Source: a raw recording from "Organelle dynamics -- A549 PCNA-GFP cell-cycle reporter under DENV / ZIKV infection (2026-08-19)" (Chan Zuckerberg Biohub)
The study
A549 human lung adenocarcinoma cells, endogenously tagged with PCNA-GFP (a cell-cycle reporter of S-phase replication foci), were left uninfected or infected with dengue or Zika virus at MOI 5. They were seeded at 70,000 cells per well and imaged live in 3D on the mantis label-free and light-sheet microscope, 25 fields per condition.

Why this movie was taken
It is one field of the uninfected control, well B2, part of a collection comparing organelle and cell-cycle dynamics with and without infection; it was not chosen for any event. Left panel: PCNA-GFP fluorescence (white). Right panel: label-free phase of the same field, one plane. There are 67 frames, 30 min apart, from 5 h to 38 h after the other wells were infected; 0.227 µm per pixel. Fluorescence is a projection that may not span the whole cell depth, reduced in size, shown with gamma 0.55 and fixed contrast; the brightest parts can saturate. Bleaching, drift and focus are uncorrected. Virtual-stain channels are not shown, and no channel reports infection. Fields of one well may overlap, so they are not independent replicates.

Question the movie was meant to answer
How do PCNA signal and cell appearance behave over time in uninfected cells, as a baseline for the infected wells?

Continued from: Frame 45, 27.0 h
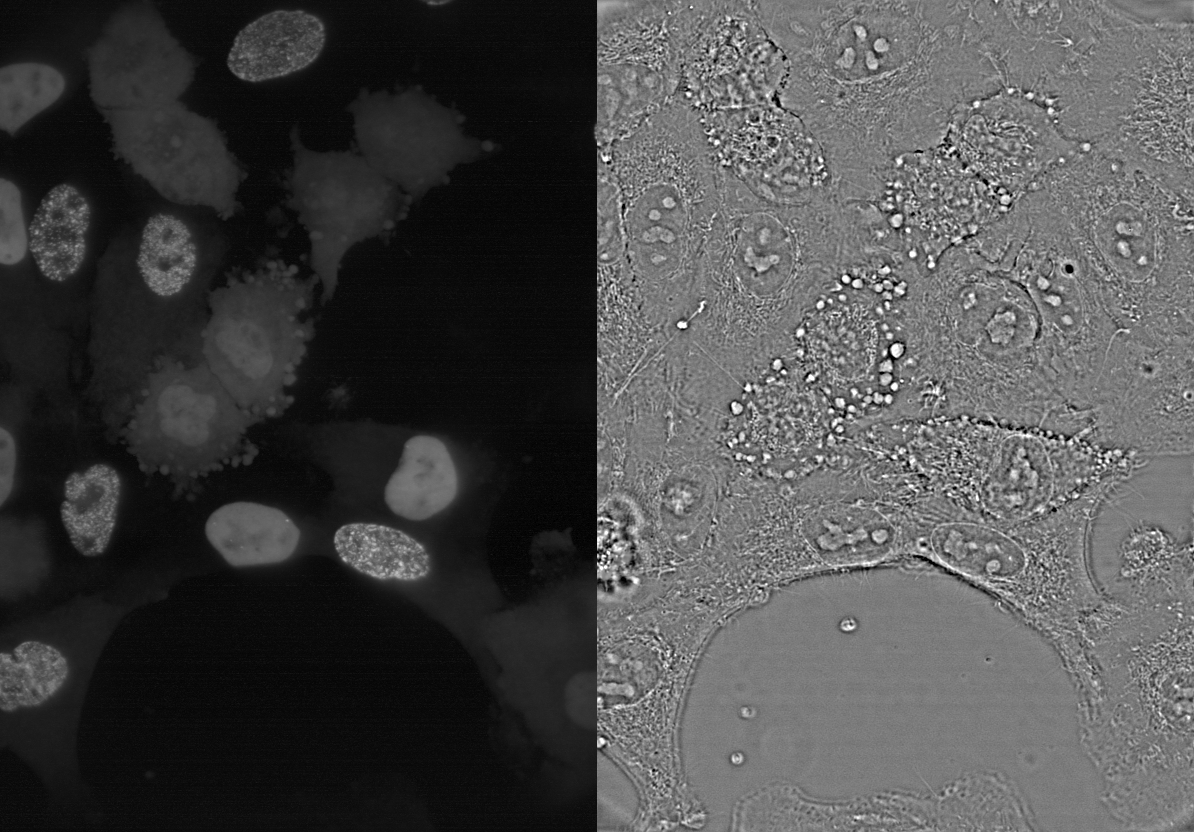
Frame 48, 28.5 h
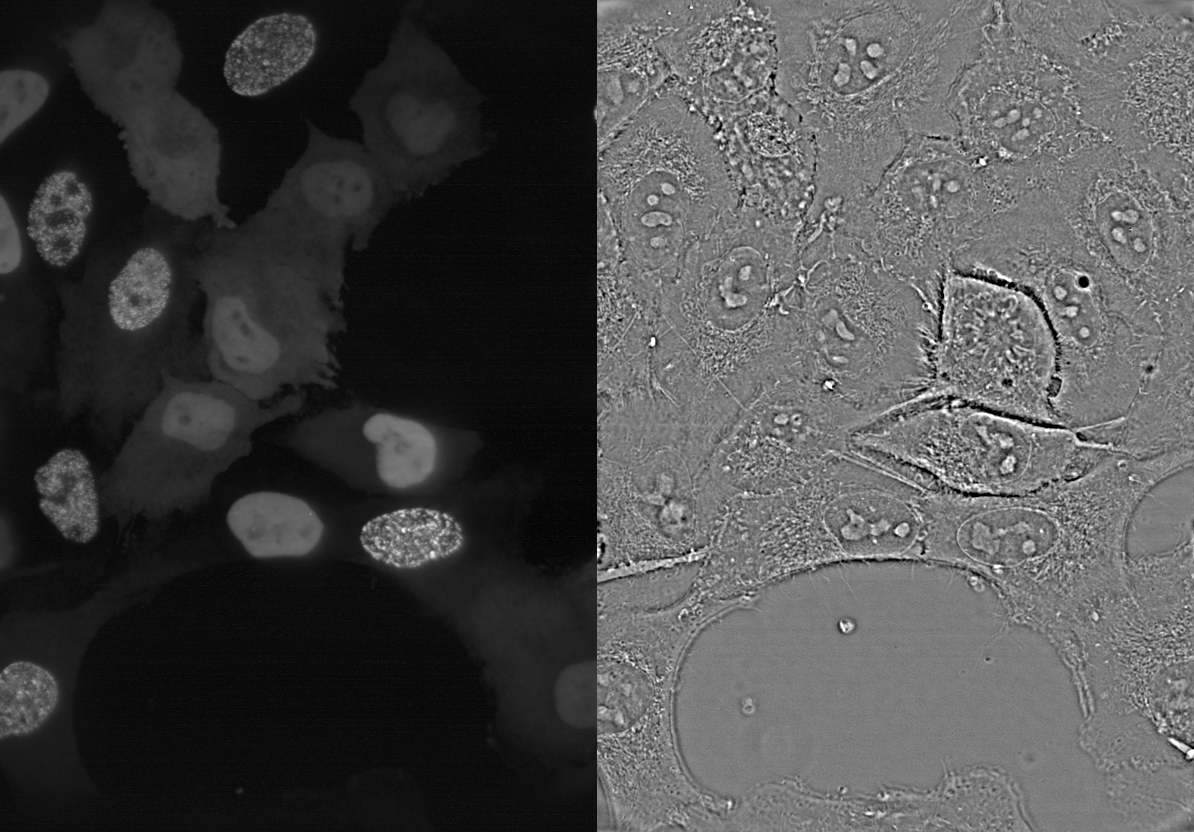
The two recent daughter pairs are settling into G1. By 27.5 h both had lost most of their blebs and were spreading, as cortical tension relaxed and adhesions re-formed. Nuclei then emerged in the lagging upper pair, and by 28.5 h both pairs hold smooth, PCNA-enriched nuclei with nucleoli as dark gaps. Cytoplasmic PCNA remains high, so import is incomplete. The more compact upper-left pair, probably born by 24.5 h, still shows little nuclear contrast, suggesting slower recovery, although cell thickness could mask it.

The free-edge nucleus still replicating gains larger, brighter foci, consistent with movement toward late S. Its neighbour, which finished by 26.5 h, stays evenly filled. The rightmost edge cell narrows and its nucleus becomes indented, yet remains intact about 3.5 h into G2.

Beside it, a cell without detectable PCNA-GFP contracts between 28.0 and 28.5 h, and its nuclear outline becomes unclear. Mitotic entry is possible, but so is reversible contraction. The refractile mass has left the field, its fate unresolved.

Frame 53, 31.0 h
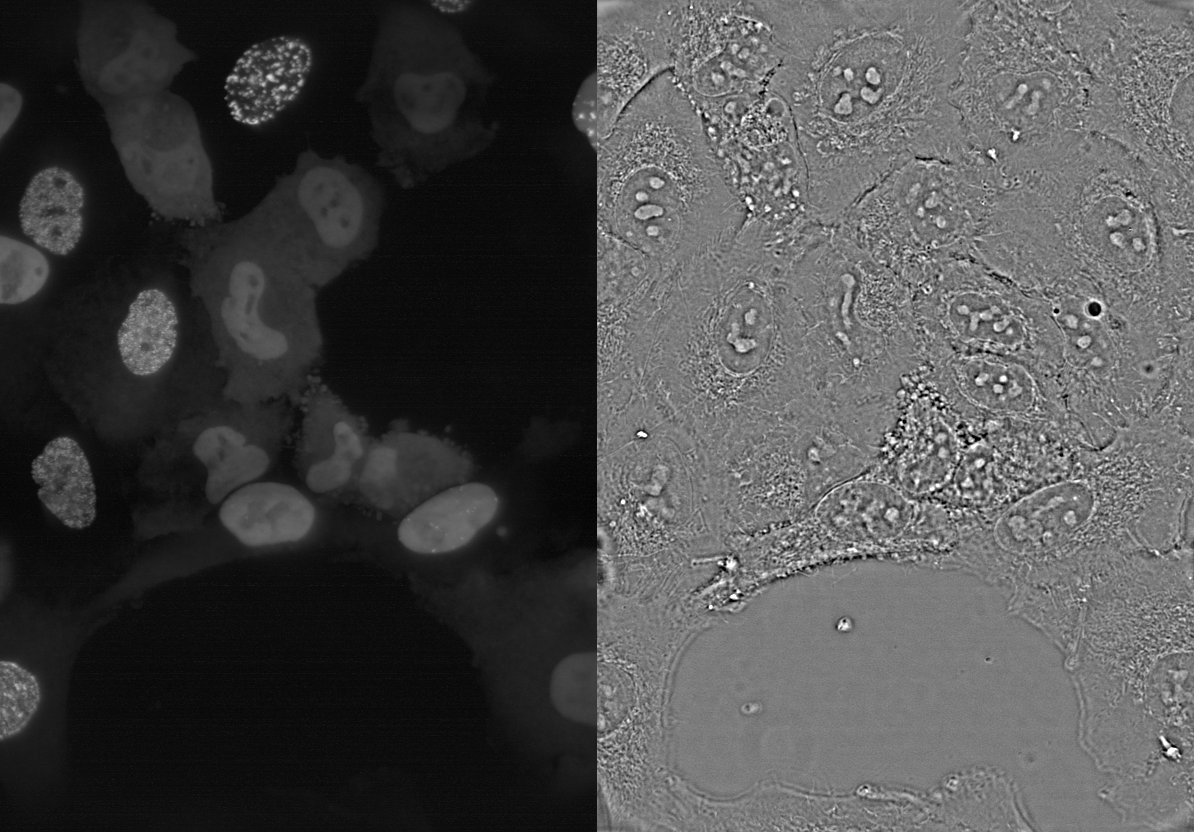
The rightmost edge cell and its neighbour without detectable PCNA-GFP both completed mitosis, so the neighbour's earlier contraction was mitotic rounding. The neighbour was round by 29.0 h, splitting by 29.5 h and two blebbing daughters by 30.0 h; nucleoli were clear by 30.5 h. The edge cell followed about half an hour later: its nucleus was intact at 29.0 h, PCNA was cell-wide by 29.5 h and two daughters were present by 30.0 h. Its G2 therefore lasted about 4–4.5 h. Lobed nuclei now regain PCNA as its daughters spread.

The last replicating free-edge nucleus finished S phase. Its foci enlarged through 30.0 h, thinned to puncta over rising diffuse PCNA by 30.5 h and had almost gone by 31.0 h, about 4.5 h after its neighbour, which remains in G2. The neighbour's cell withdrew its long process between 30.5 and 31.0 h, probably by adhesion release under tension. The topmost nucleus has entered a late-S pattern. The compact upper-left pair now shows faint lobed nuclei, still without foci.

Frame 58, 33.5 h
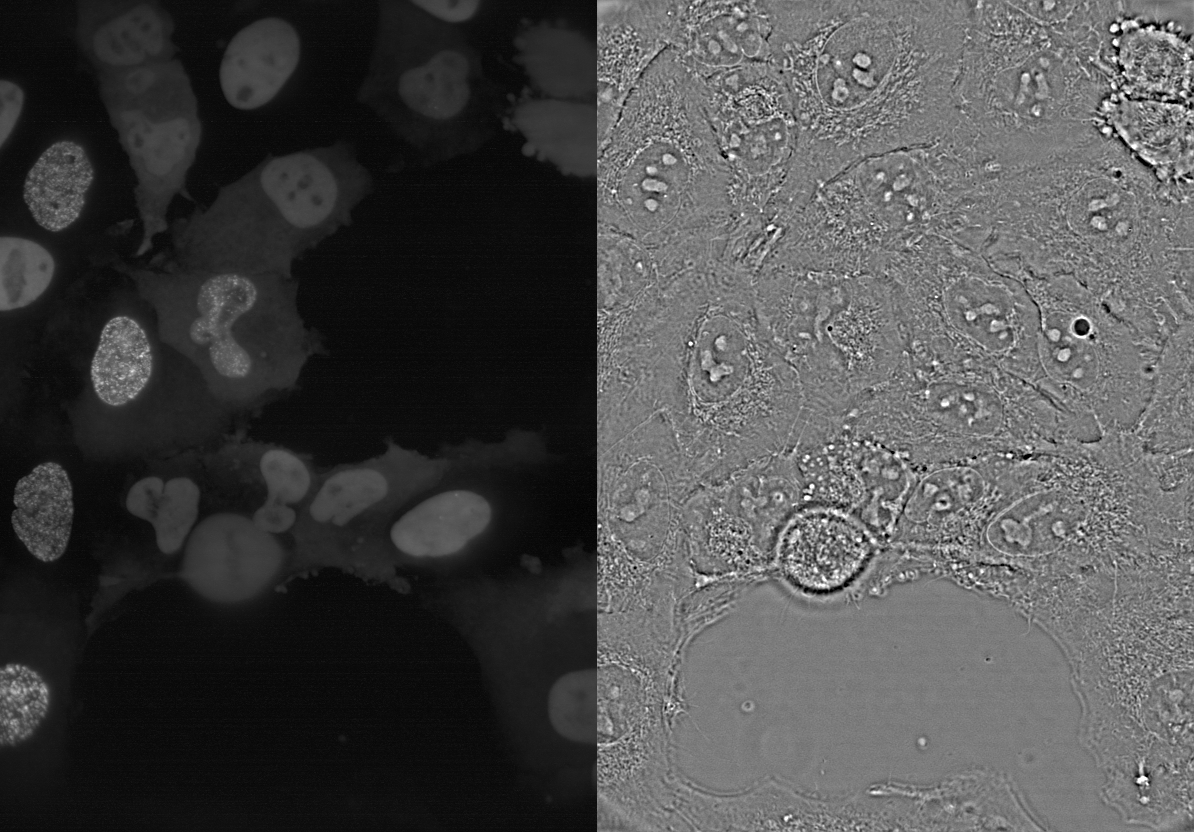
The left free-edge cell has entered mitosis after an unusually long G2. Its nucleus was intact but deeply indented at 33.0 h; by 33.5 h the cell was round and anchored by retraction fibres, with PCNA spread throughout. A faint dark band across it may be the metaphase plate excluding PCNA. Its S phase ended by 26.5 h, so G2 took about 6.5–7 h, while its neighbour remains in G2.

A cell at the upper right took a shorter route. Its partly visible nucleus had puncta at 31.0 h and was smooth by 31.5 h; the cell was round by 33.0 h and two blebbing daughters by 33.5 h. The topmost nucleus cleared its late-S foci by 32.0 h and is probably in G2.

The lobed mid-sheet nucleus, from the division at 26.5 h, entered S phase between 33.0 and 33.5 h, a G1 near 7 h. Foci fill all its lobes, so its irregular shape does not prevent replication. Its sister, whose nucleus has become lobed beside the free edge, stays diffuse, as do the newer edge daughters.

The compact upper-left pair, born by 24.5 h, is also still without foci. Beside the main nucleus of the lower cell a small separate body takes up PCNA from about 32.5 h, probably a micronucleus or detached lobe, which would fit faulty chromosome segregation at that division.

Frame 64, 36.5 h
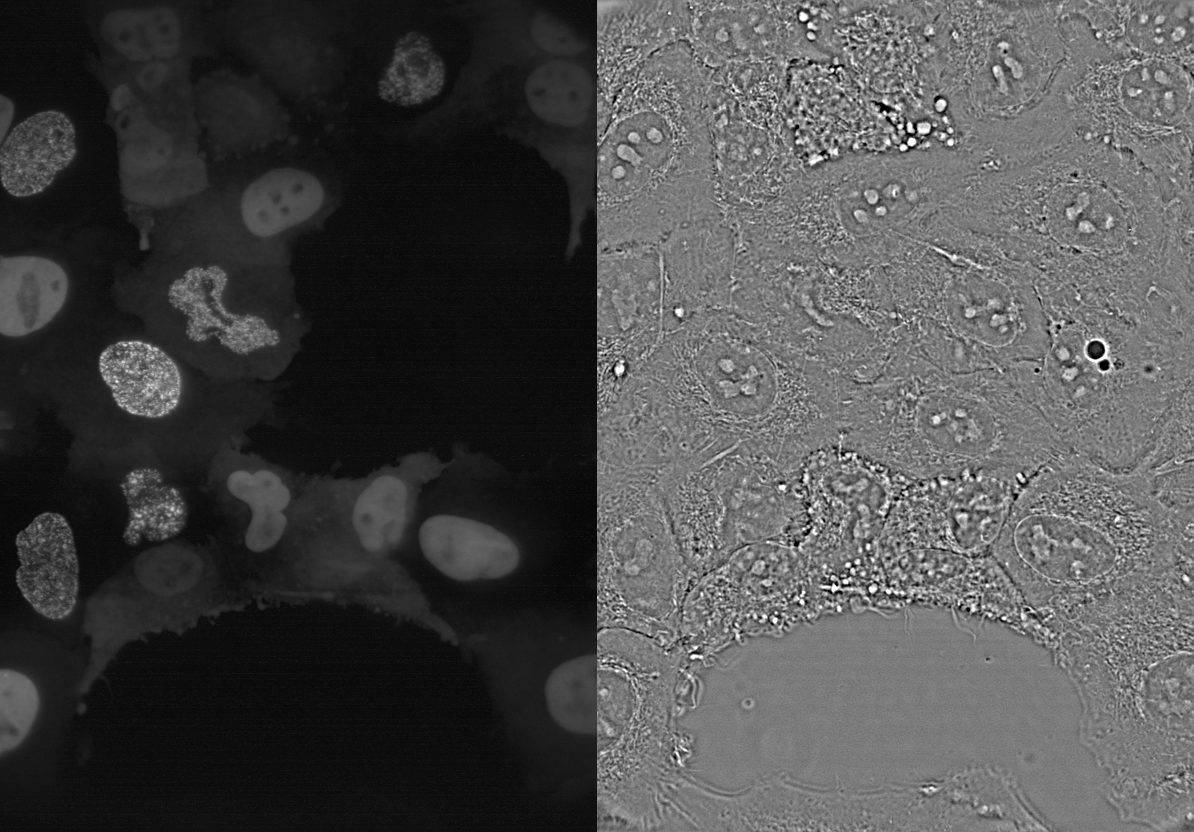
The long-G2 free-edge cell completed cytokinesis: it was two daughters by 34.0 h, separating across the dark band seen at 33.5 h, which supports reading that band as the metaphase plate. The daughters flattened along the edge, linked by a persistent dense strand, probably an intercellular bridge. By 36.5 h one shows a faint nucleus, so nuclear import is only partly restored. Its bright neighbour stays intact, now at least 5.5 h into G2.

The topmost G2 cell lost its nuclear boundary between 35.0 and 35.5 h, giving a G2 near 3–3.5 h. It blebbed by 36.0 h, and two blebbing bodies with dim PCNA at 36.5 h are probably its daughters.

Two further nuclei entered S phase, both in daughters born in view. One near the top, from the pair that separated by 27.0 h, was granular by 34.5 h, a G1 near 7.5 h; its sister in the upper mid-sheet is still diffuse. The lobed edge nucleus gained foci between 36.0 and 36.5 h. It is the sister of the lobed mid-sheet nucleus, which keeps replicating as it deforms, so their G1 phases lasted about 10 and 7 h. Meanwhile the lower-left nucleus cleared its coarse late-S foci by 36.0 h, about 15.5 h after it became focal.

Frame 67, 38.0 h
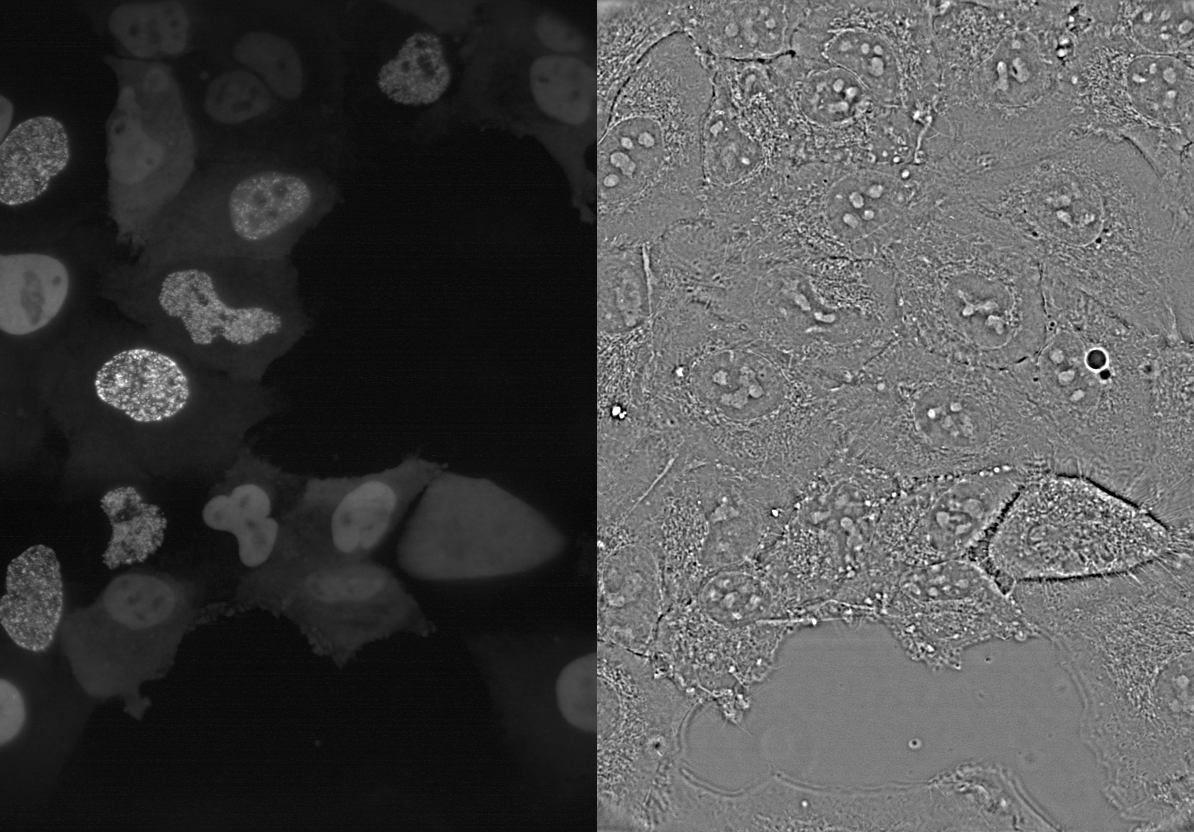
The bright free-edge cell has finally entered mitosis. Its nucleus was intact at 37.5 h; by 38.0 h the cell had drawn in, thickened and put out retraction fibres, with PCNA cell-wide, so its envelope had broken down. Its foci cleared by 31.0 h, giving a G2 of about 6.5–7 h, matching its neighbour. The 4.5 h lag between them at S-phase exit was thus carried into mitosis. This cell is a daughter born by 8.5 h that became focal at 16.0 h, so almost a whole cycle has been seen: G1 near 7.5 h, S about 15 h and G2 about 7 h, roughly 30 h in all.

The topmost blebbing bodies were indeed daughters: both had PCNA-enriched nuclei with nucleoli by 37.5 h. The edge daughters likewise rebuilt clearer nuclei as they broke the smooth edge, extending thin protrusions by 37.0 h and broader lamellae into open substrate by 37.5 h. A ragged strand remains between them, so abscission is uncertain.

An upper mid-sheet nucleus entered S phase between 37.5 and 38.0 h, a G1 of about 11 h. Its sister is the nucleus near the top that turned granular by 34.5 h, so the two G1 phases differ by about 3.5 h. The brightest replicating nucleus gains a stronger rim, suggesting mid S.

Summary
PCNA clamps move between a diffuse nuclear pool and replication foci, so these uninfected A549 cells report their own cycle. At 5 h the field already mixed replicating and non-replicating nuclei. At S-phase entry diffuse PCNA became focal within about an hour (6.0 h, four edge cells near 10.5 h, others through 38.0 h). Late in S phase, foci became fewer and larger, then vanished within about an hour as PCNA returned to the nucleoplasm (11.5, 22.0, 23.0, 26.5 h). Six nuclei followed from entry to exit took about 15–16.5 h. After a G2 of roughly 2–7 h, cells rounded and PCNA spread cell-wide as the envelope broke down. Thirteen divisions with both daughters in view followed, from 8.5 h to 36.5 h, with others partly seen at the margins, the first near 7.5 h, and another cell was in mitosis at 38.0 h. Daughters blebbed, respread and refilled their nuclei with PCNA; nine of them began replicating again after about 7–12 h. One daughter was followed from birth by 8.5 h to mitosis at 38.0 h, a cycle of about 30 h. Cells meanwhile migrated and spread, and the open gap shrank from about 32% to 9% of the field. One refractile cell left the field, its fate unresolved.

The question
The movie answers this partly. It shows the qualitative baseline clearly: diffuse PCNA in G1 and G2, foci in S phase (13.0, 21.0 h), cell-wide PCNA in mitosis (26.0, 38.0 h), and blebbing daughters rebuilding nuclei (27.0 h). Cycling continues to the end, with no progressive rounding or loss of adhesion across the sheet. Normal appearance therefore includes transient blebbing, retraction fibres, lobed nuclei and a probable micronucleus, none of which alone should be scored as infection. It does not give a population rate: one field holds few cells, and some leave or lack detectable PCNA-GFP. Uncorrected bleaching, focus and saturation limit intensity comparisons. Infected wells are needed to show any difference.

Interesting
1. S phase is long and fairly uniform: about 15–16.5 h in six nuclei, and roughly 13 and 18 h in two nuclei of another field of this well. Three other human lines with a PCNA reporter averaged 7.6–10.1 h (PMC6423720), so replication stress, light exposure, the tag or this line itself could be slowing completion. Confidence in the durations is good, in the cause low. Test with EdU pulses and DNA-fibre assays, varying light dose and comparing untagged cells.

2. G1 and G2 vary much more than S, as in those lines (PMC6423720). In four sister pairs one cell began replicating about 3–4.5 h before the other (near 7.5 and 12, 9 and 12, 7 and 10, 7.5 and 11 h); sisters that inherit equal cyclin D1 can also differ in G1 (PMC5464964). G2 ran from 2 h to 6.5–7 h, and the two longest belonged to neighbouring edge cells that are not sisters, so edge mechanics, inherited damage or chance could explain them. I am fairly sure of the variation, but not of its cause. Test with lineage tracking, p21, 53BP1 and CDK-activity reporters, and ATR or WEE1 inhibition.

3. Edge cells contracted and blebbed repeatedly while keeping replication foci (9.5, 19.0, 20.5 h). This suggests actomyosin bursts independent of mitosis or death. Confidence is high for reversibility, low for mechanism. Test with a myosin reporter, ROCK inhibition and a caspase sensor.

